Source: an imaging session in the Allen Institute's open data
# Inhibition in the visual cortex of a mouse that quit its task and ran for an hour

Four and a half minutes into a visual task, this mouse collected its last drop of water. It took to running instead and hardly stopped for 65 minutes, covering about 570 metres. The pictures kept coming, and it let 328 consecutive chances of reward go by.

That left something hard to arrange on purpose: 618 inhibitory neurons of primary visual cortex, watched while behaviour stayed nearly constant and the screen went from flashed pictures to plain grey to a film. A third of these cells were held down by the pictures. They climbed in every pause between flashes, and when the flashes ended they stayed high for five minutes. A larger, deeper group rose with each picture instead. Vision often pushed the two groups apart, while the cortex's own fluctuations moved them together. There were two further surprises. One picture out of eight, once repeated, held half of all the cells at their highest level, and steady running lifted deeper cells but hardly touched layer 1.

## The circuit and the experiment

Cortical inhibition comes from several families of cells. Parvalbumin (PV) cells inhibit the cell bodies of excitatory neurons, and somatostatin (SST) cells inhibit their dendrites. Cells containing vasoactive intestinal peptide (VIP) mainly inhibit SST cells and are inhibited by them in return. Layer 1, just under the surface, has inhibitory cells of its own among the tips of excitatory dendrites.

In this six-month-old male, the calcium indicator jGCaMP8s was targeted to all inhibitory families, so any assignment of a cell to a family below is an inference. A two-photon microscope recorded eight planes, each 400 µm wide, from 32 to 322 µm deep, about 9.5 times a second. Layer 1 here means the shallowest plane. Brief responses are given as ΔF/F, the rise in fluorescence above a cell's baseline. Comparisons between long periods are percentage changes in fluorescence. Neither is a firing rate.

The mouse was at a late stage of training in change detection. One of eight natural images flashed for 250 ms, followed by 500 ms of grey, and repeated until another image replaced it. Licking at the change earned water. Five minutes of grey came before the hour-long task and five after it, followed by ten showings of a 30-second film. After five free rewards, the mouse caught six of its first ten changes while mostly sitting still. It then licked only twice more, and ran at an average of 15 cm/s. Results come from the running period unless stated otherwise.

## Two groups take turns

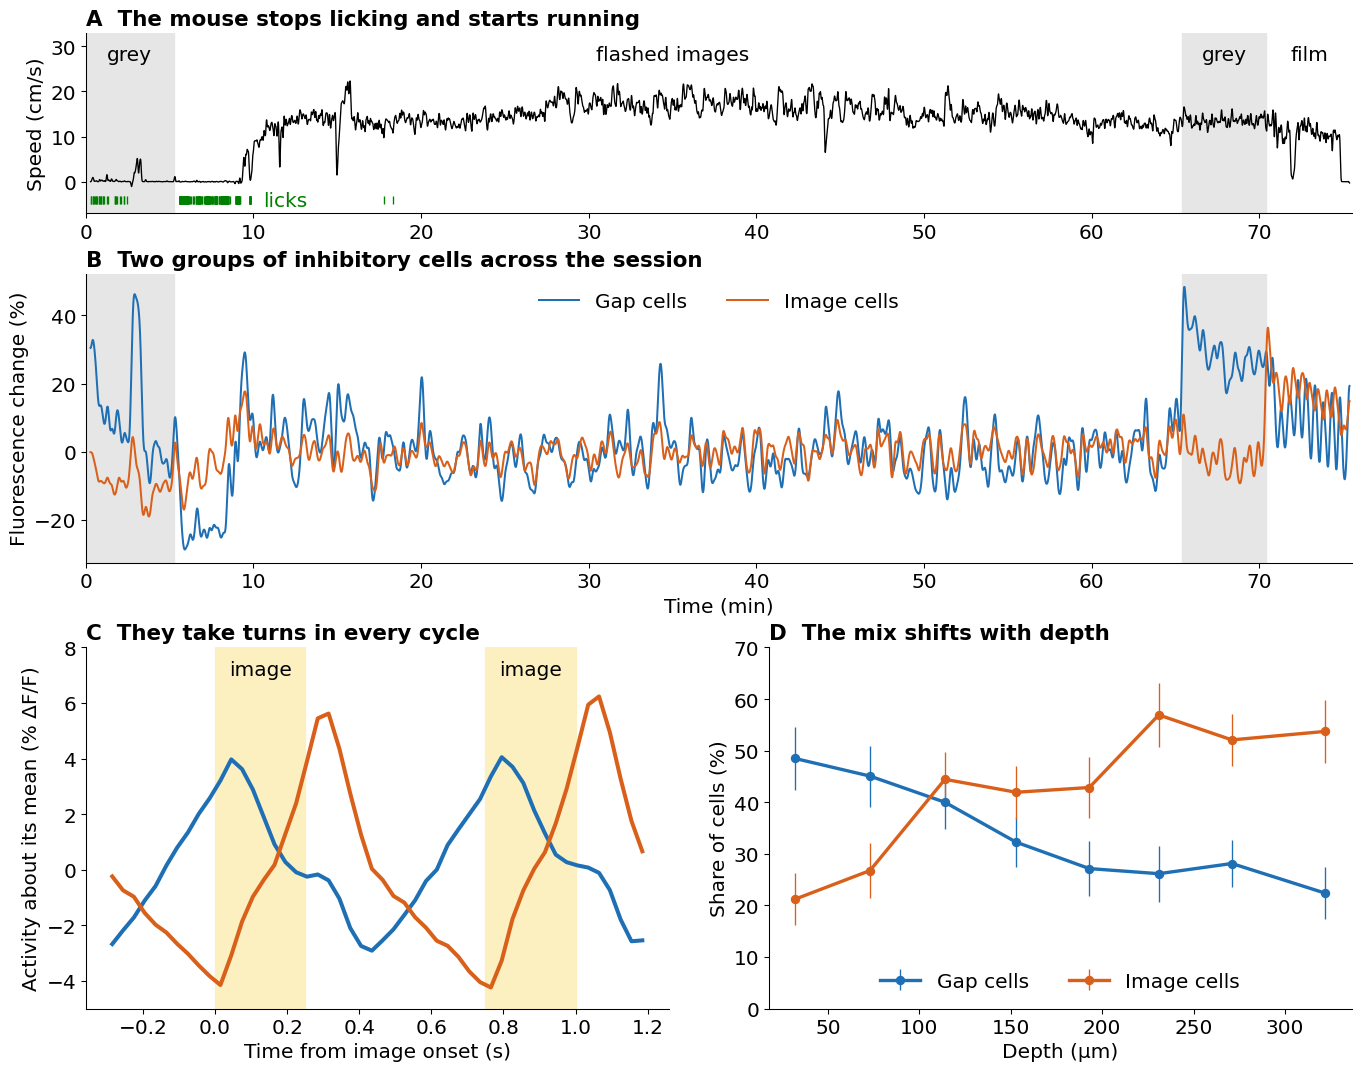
The flashes divided the cells by timing (panel C). In 265 cells (43%), called image cells here, calcium rose during the picture and peaked about 0.3 s after its onset. In 208 cells (34%), called gap cells, calcium climbed through the grey interval, peaked about 0.05 s into the next picture and then fell. The average swings were about 10% and 7% ΔF/F. The other 23% of cells leaned neither way. The groups are the two sides of a continuum, but each cell held its place on it: responses in the two halves of the run correlated at 0.98, and scrambling the flash times left no cell in either group.

The mix shifted with depth (panel D). In the two planes above 80 µm, 47% of cells were gap cells and 24% were image cells. Below 200 µm the shares were 26% and 54%. There was little sign of patches across the cortex, since close neighbours belonged to the same group only slightly more often than distant cells (56% against 52%).

Running does not explain the rhythm. The mouse's speed rippled by 0.9 cm/s with each flash, but that could account for only about 3% of the gap cells' swing. Glow from the surrounding mesh of fibres, the neuropil, matters more. Gap cells made up half of the third of cells that stood out most from it, but only 16% of the dimmest third. Before it was subtracted, the fall during the picture was visible in only 61% of gap cells. The climb during grey, however, was visible in 99%, and was about three times the climb in the neuropil.

Other work found this climb in VIP cells of mice viewing familiar images in the same task (Garrett et al., 2020, eLife). PV and SST cells that respond to gratings are almost all excited, whereas suppressed cells occur in the VIP, Lamp5 and Sncg families (Bugeon et al., 2022, Nature). Gap cells therefore probably come from those three families. Image cells probably include PV and SST cells driven by local excitation, along with the many VIP and Lamp5 cells that vision also excites.

## The climb looks like release from suppression

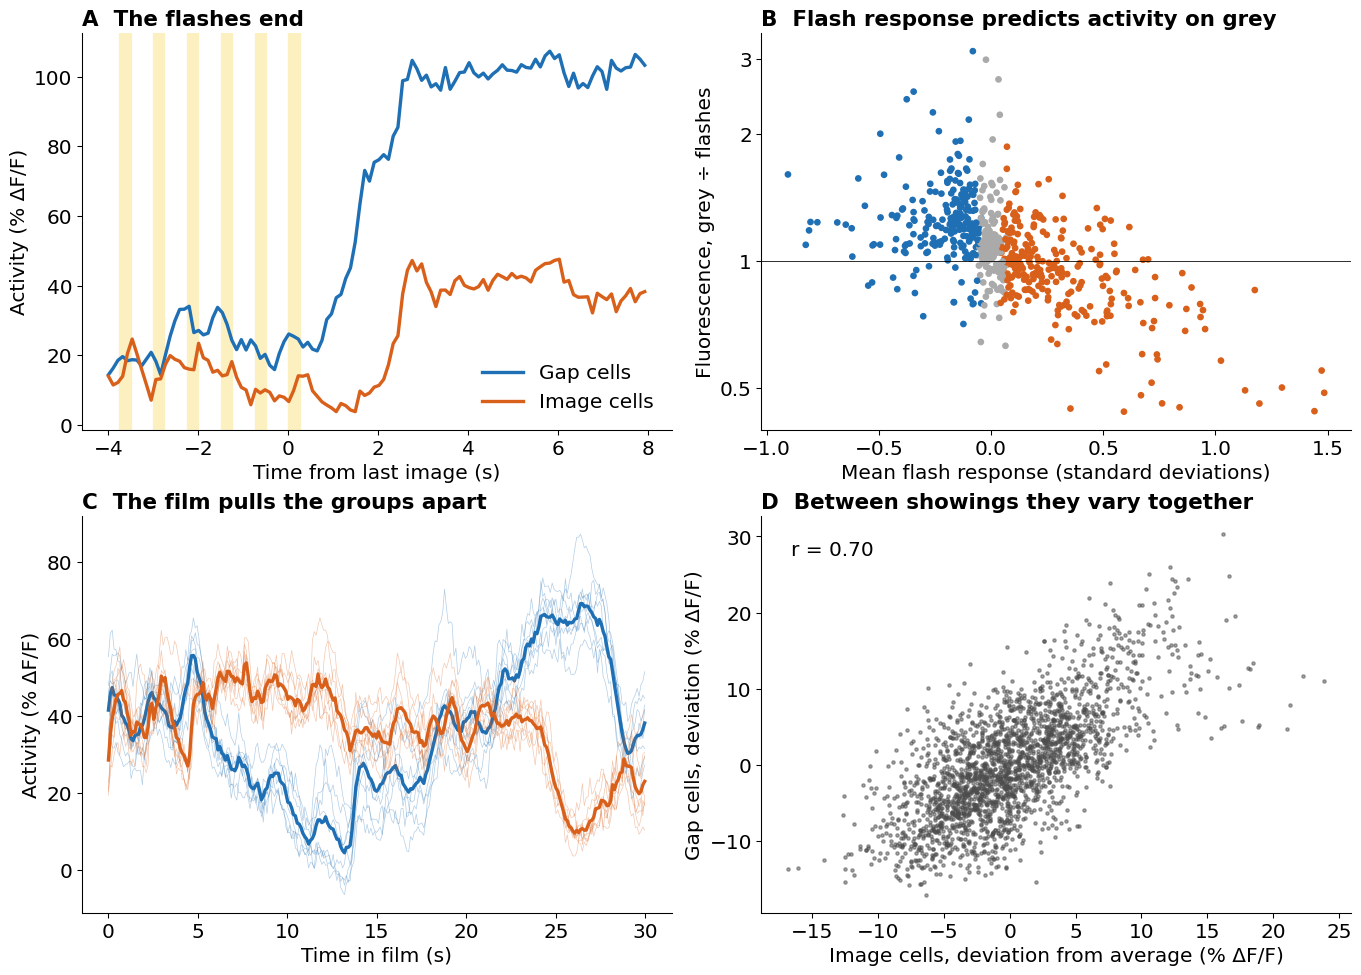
A signal that builds up before a predictable picture might be anticipating the picture or a reward. This session argues against the reward. Gap cells climbed throughout an hour in which the mouse neither sought nor received water. Their climb was larger then than while it sat and licked (4.0% against 2.5% ΔF/F), though running itself may explain the increase.

The end of the task tested the other idea (panel A). When the next flash failed to come, gap cells kept rising, from about 25% to 100% ΔF/F within three seconds. Image cells first sank and then jumped after about two seconds, perhaps because the mouse noticed that something was different. The image cells settled back, but the gap cells came only part of the way down. Over the five minutes of grey, 90% of them were brighter than in the last five minutes of flashes, by a median of 22%, and they were still up by 19% in the final minute. Image cells were down by 5%. Running speed had barely changed, from 12.7 to 13.5 cm/s.

Across all cells, the lower the response to a flash, the greater the gain on grey (panel B; rank correlation −0.57). This held in every plane and without neuropil subtraction. Among gap cells alone, however, the size of the dip said almost nothing about the gain. Depth mattered more: gap cells gained 53% in layer 1, against 16% below 150 µm. The reverse happened at the start of the session: with the mouse still, gap cells were 20% dimmer during the flashes than on the preceding grey, while image cells were unchanged.

An expectation of the next flash should not survive five minutes without one. The simpler reading is that gap cells have a steady drive which pictures interrupt, and that each half-second climb is the beginning of a recovery that gets cut short. This fits the known suppression of VIP cells by high contrast, which drives SST cells (Millman et al., 2020, eLife). That image cells supply the suppression is a guess. The flashes also ended only once and always kept the same rhythm, so a timing signal could still ride on top of the recovery.

## A film separates the groups, and internal fluctuations unite them

The film had no flashes and played no part in defining the groups, yet it split them along the same line (panel C). From 7 to 13 seconds, image cells averaged 46% ΔF/F and gap cells 17%. Around 26 seconds they had traded places, at 13% and 66%. Of the gap cells, 88% preferred the later passage, compared with 20% of image cells. Across the middle eight showings, the two average time courses correlated at −0.59. Randomly chosen groups of cells never correlated below +0.65.

The groups were not locked in opposition, however. When gap cells were more active than usual at a given moment of the film, so were image cells (panel D; correlation +0.70). On the grey screen they also rose and fell together (+0.72). If inhibition between them dominated, a chance rise in one should have lowered the other. They seem instead to share a fluctuating input, probably arousal or local excitation, while the scene sets the balance between them.

The opposition has limits. Much of it came from the film's last six seconds, without which the correlation was −0.20, and 7% of arbitrary time shifts between the two slow curves produced an opposition as strong. It was absent on the first showing, when both groups surged, and on the last, when the mouse mostly stood still. With the shared neuropil glow left in, the correlation was near zero, although individual cells still divided the same way (83% against 14%). A plausible guess is that the late passage offers this patch of cortex little contrast and so acts like grey.

## One picture sustains the most activity

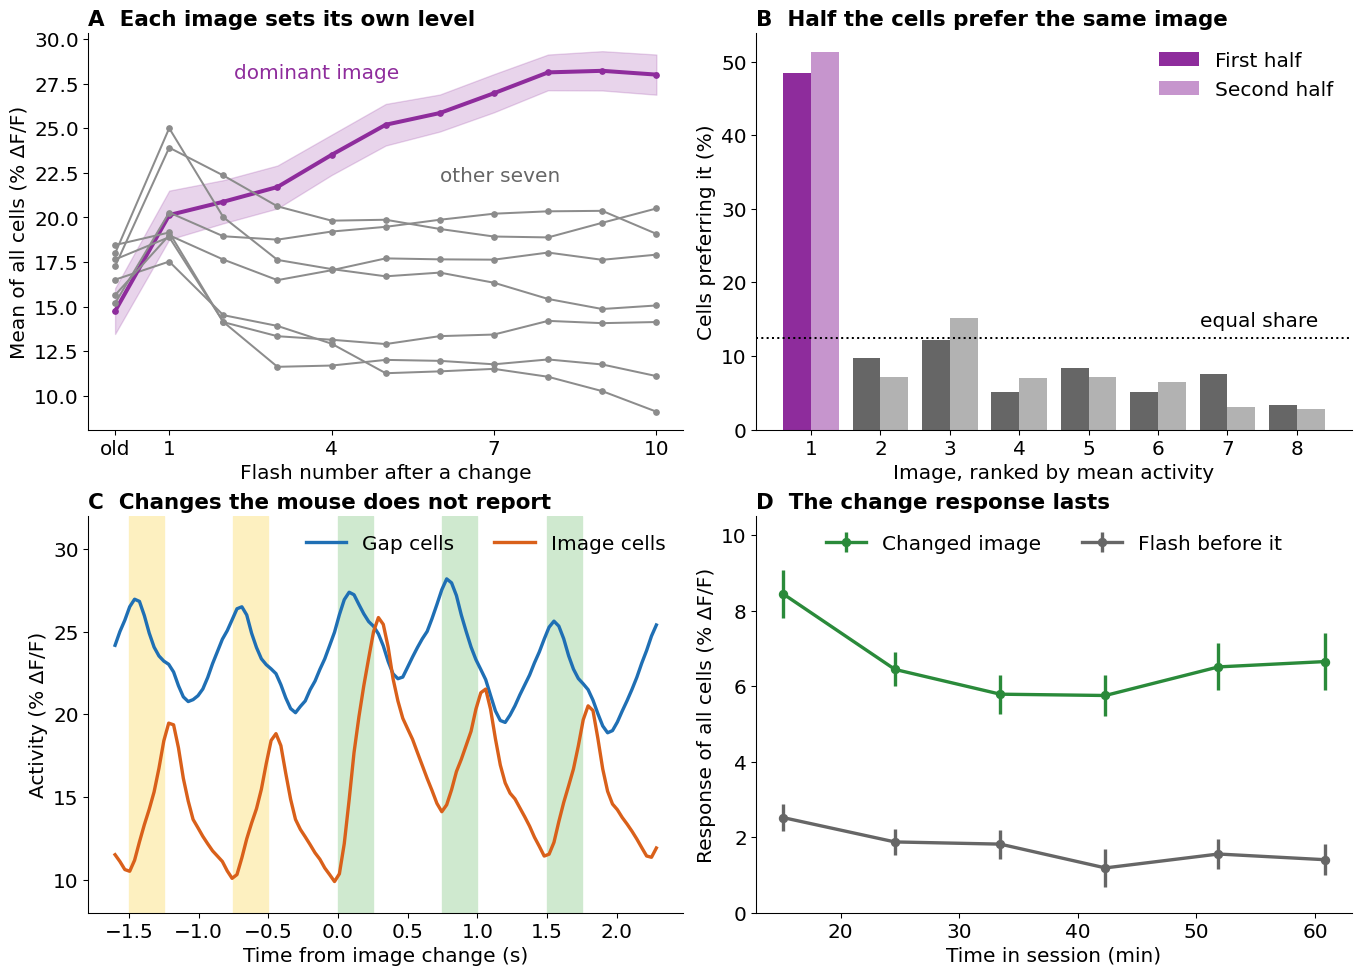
Each image held the whole population at its own level, and one stood well above the rest (panel A). By the sixth to tenth flash, seven images sustained averages of 11% to 20% ΔF/F. The eighth sustained 27%. It gave the highest level in 51% of all cells, where an even split would give 12.5% (panel B). It led in every sixth of the run. In all, 41% of cells chose it independently in both halves, an agreement that none of 1,000 shuffles reached. The preference lay in the sustained level: judged by the brief rise with each repeated flash, this image ranked fifth and was best for only 15% of cells.

This image broke the opposition between the groups, being the favourite of 58% of gap cells and 40% of image cells. Its hold was strongest at 231 µm (65% of cells) and weakest in layer 1 (27%). The neuropil shared the preference, but so did 49% of the cells that stood out most brightly from it. The mouse ran at much the same speed for every image. General arousal is unlikely to be the whole story, because the cells this image lifted most were only loosely those that followed the population's spontaneous swings (rank correlations of 0.2 to 0.4).

The level builds over five or six seconds, and much of that rise is probably calcium accumulating. In estimates of firing that allow for calcium's slow decay, about three quarters of the image's lead over the average picture was present on the first flash. Two other images matched it there, but their responses fell further with repetition.

The shared bias did not erase detail. The pattern across cells identified the image on all held-out repeat flashes, and gap cells alone managed 99%. One possible source of the bias is pooling. Inhibitory cells are known to sum input from many nearby excitatory cells, so a picture that keeps driving this small patch of cortex would lift most of them at once. The pictures were not available for inspection, so the responsible feature is unknown, and an effect through pupil size remains possible.

## The cells register changes that the mouse does not report

Across 323 unrewarded changes, the first flash of a new image raised the population by 6.6% ΔF/F, against 2.0% for the same images once repeated (panels C and D). In estimated firing the ratio was a more modest 1.8, and the excess was gone by the second flash. Of all cells, 61% responded reliably more to a change and fewer than 1% responded less. The enhanced cells included 77% of image cells and 47% of gap cells, whose usual dip became shallower.

An hour without reward barely wore this down. The excess was 5.3%, 3.8% and 4.6% ΔF/F in successive thirds of the run, and only 0.5% on trials when a change was due but the image stayed the same. The mouse slowed by about 0.5 cm/s at a change, so it was not wholly oblivious, but the excess was just as present when it sped up.

The probable source is adaptation. Pathways carrying a repeated image weaken, and a new image arrives through rested ones. Cortex evidently supplies this signal whether or not the animal acts on it. Six successful trials are too few to say what engagement would add.

## Steady running lifts deeper cells but hardly layer 1

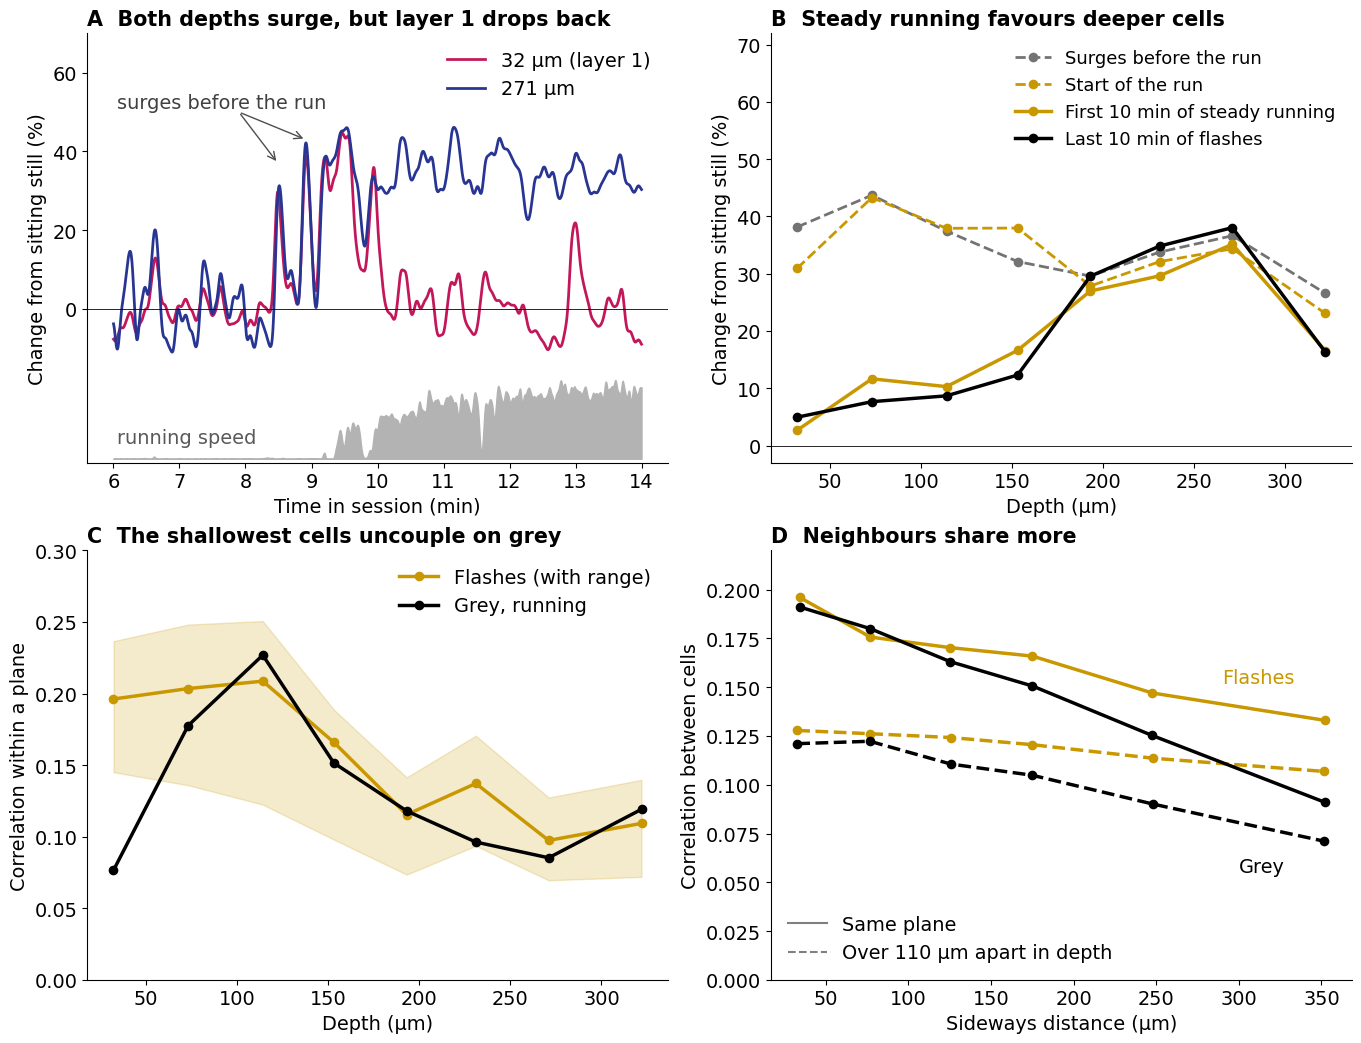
Running is known to raise the activity of VIP, SST and PV cells during visual stimulation (Pakan et al., 2016, eLife). Here, the first ten minutes of steady running raised 64% of cells by more than a tenth over their level in the sitting mouse, and lowered 8% by as much. The median gain was 42% for gap cells and 10% for image cells.

As the mouse set off, every plane brightened by 23% to 43% (panels A and B). This did not require running: two surges about as large came in the preceding minute, while the mouse only fidgeted. The depths then parted. Within about a minute layer 1 had dropped back, even as the mouse accelerated. Its gain went from 31% at the start to 3% over the next ten minutes. Cells at 271 µm kept 35%, the most of any plane, and those at 322 µm kept 17%. At the end of the flashes, layer 1 and the plane at 271 µm still stood at 5% and 38%.

The film agreed: compared with one brief rest, running raised cells at 271 µm by 17% and left layer 1 about unchanged. Once the run was under way, speed itself mattered little. It predicted at most 2% of the variation in mean activity, whereas the identity of the image predicted 22%.

One guess is that all depths follow bursts of arousal, and deeper cells also follow an input that lasts as long as locomotion does. Another is that deeper cells shut layer 1 down: in auditory cortex, SST cells strongly inhibit a major class of layer 1 cells and receive much less inhibition in return (Abs et al., 2018, Neuron). The evidence rests on very few transitions, and the main one coincided with the mouse giving up the task. The neuropil showed a similar depth profile, so changes in blood flow or tissue position could contribute.

## Without pictures, partnerships persist but layer 1 loosens

Pairs of cells that fluctuated together on the final grey screen tended to be the pairs that had fluctuated together around their average picture responses. The two patterns of coupling correlated at 0.46, against about zero for time-shifted traces. Similar taste in images was a much weaker guide to coupling on grey (0.12), though eight pictures measure taste only coarsely.

Coupling fell gently with distance (panel D). On grey, cells within 75 µm of each other correlated at 0.18 on average, and cells more than 300 µm apart at 0.09. During flashes the values were 0.19 and 0.13. The decline also appeared between cells in different planes, so it is not just light spilling between neighbours. Most of the shared signal was also present in the neuropil, and removing everything a cell had in common with its surroundings left correlations of only 0.05 and 0.03 during flashes. A broad common input with a weaker local part would produce this pattern.

Layer 1 was again the exception (panel C). During flashes its cells correlated at 0.20, and never below 0.14 in eleven separate stretches. When the mouse ran on grey, this fell to 0.08, while cells at 73 and 114 µm stayed near 0.2. Layer 1 had not gone quiet. Its shared fluctuation was as large as before, but its individual cells varied about one and a half times as much, each in its own way. Grey alone did not do this, because the correlation was 0.17 on grey at rest. Perhaps pictures impose a common inhibition on these cells, and lifting it in an active animal lets each follow its own long-range inputs.

## What this suggests

In this one patch of one mouse, a blank screen did not quieten the inhibitory population. It shifted activity towards a different, more superficial set of inhibitory cells. The alternation with each flash, the response to change and the picture preferences all ran on without any task performance. Whether gap cells and image cells correspond to molecular families, and what their alternation does to the excitatory neurons around them, needs recordings in which those cells are identified.

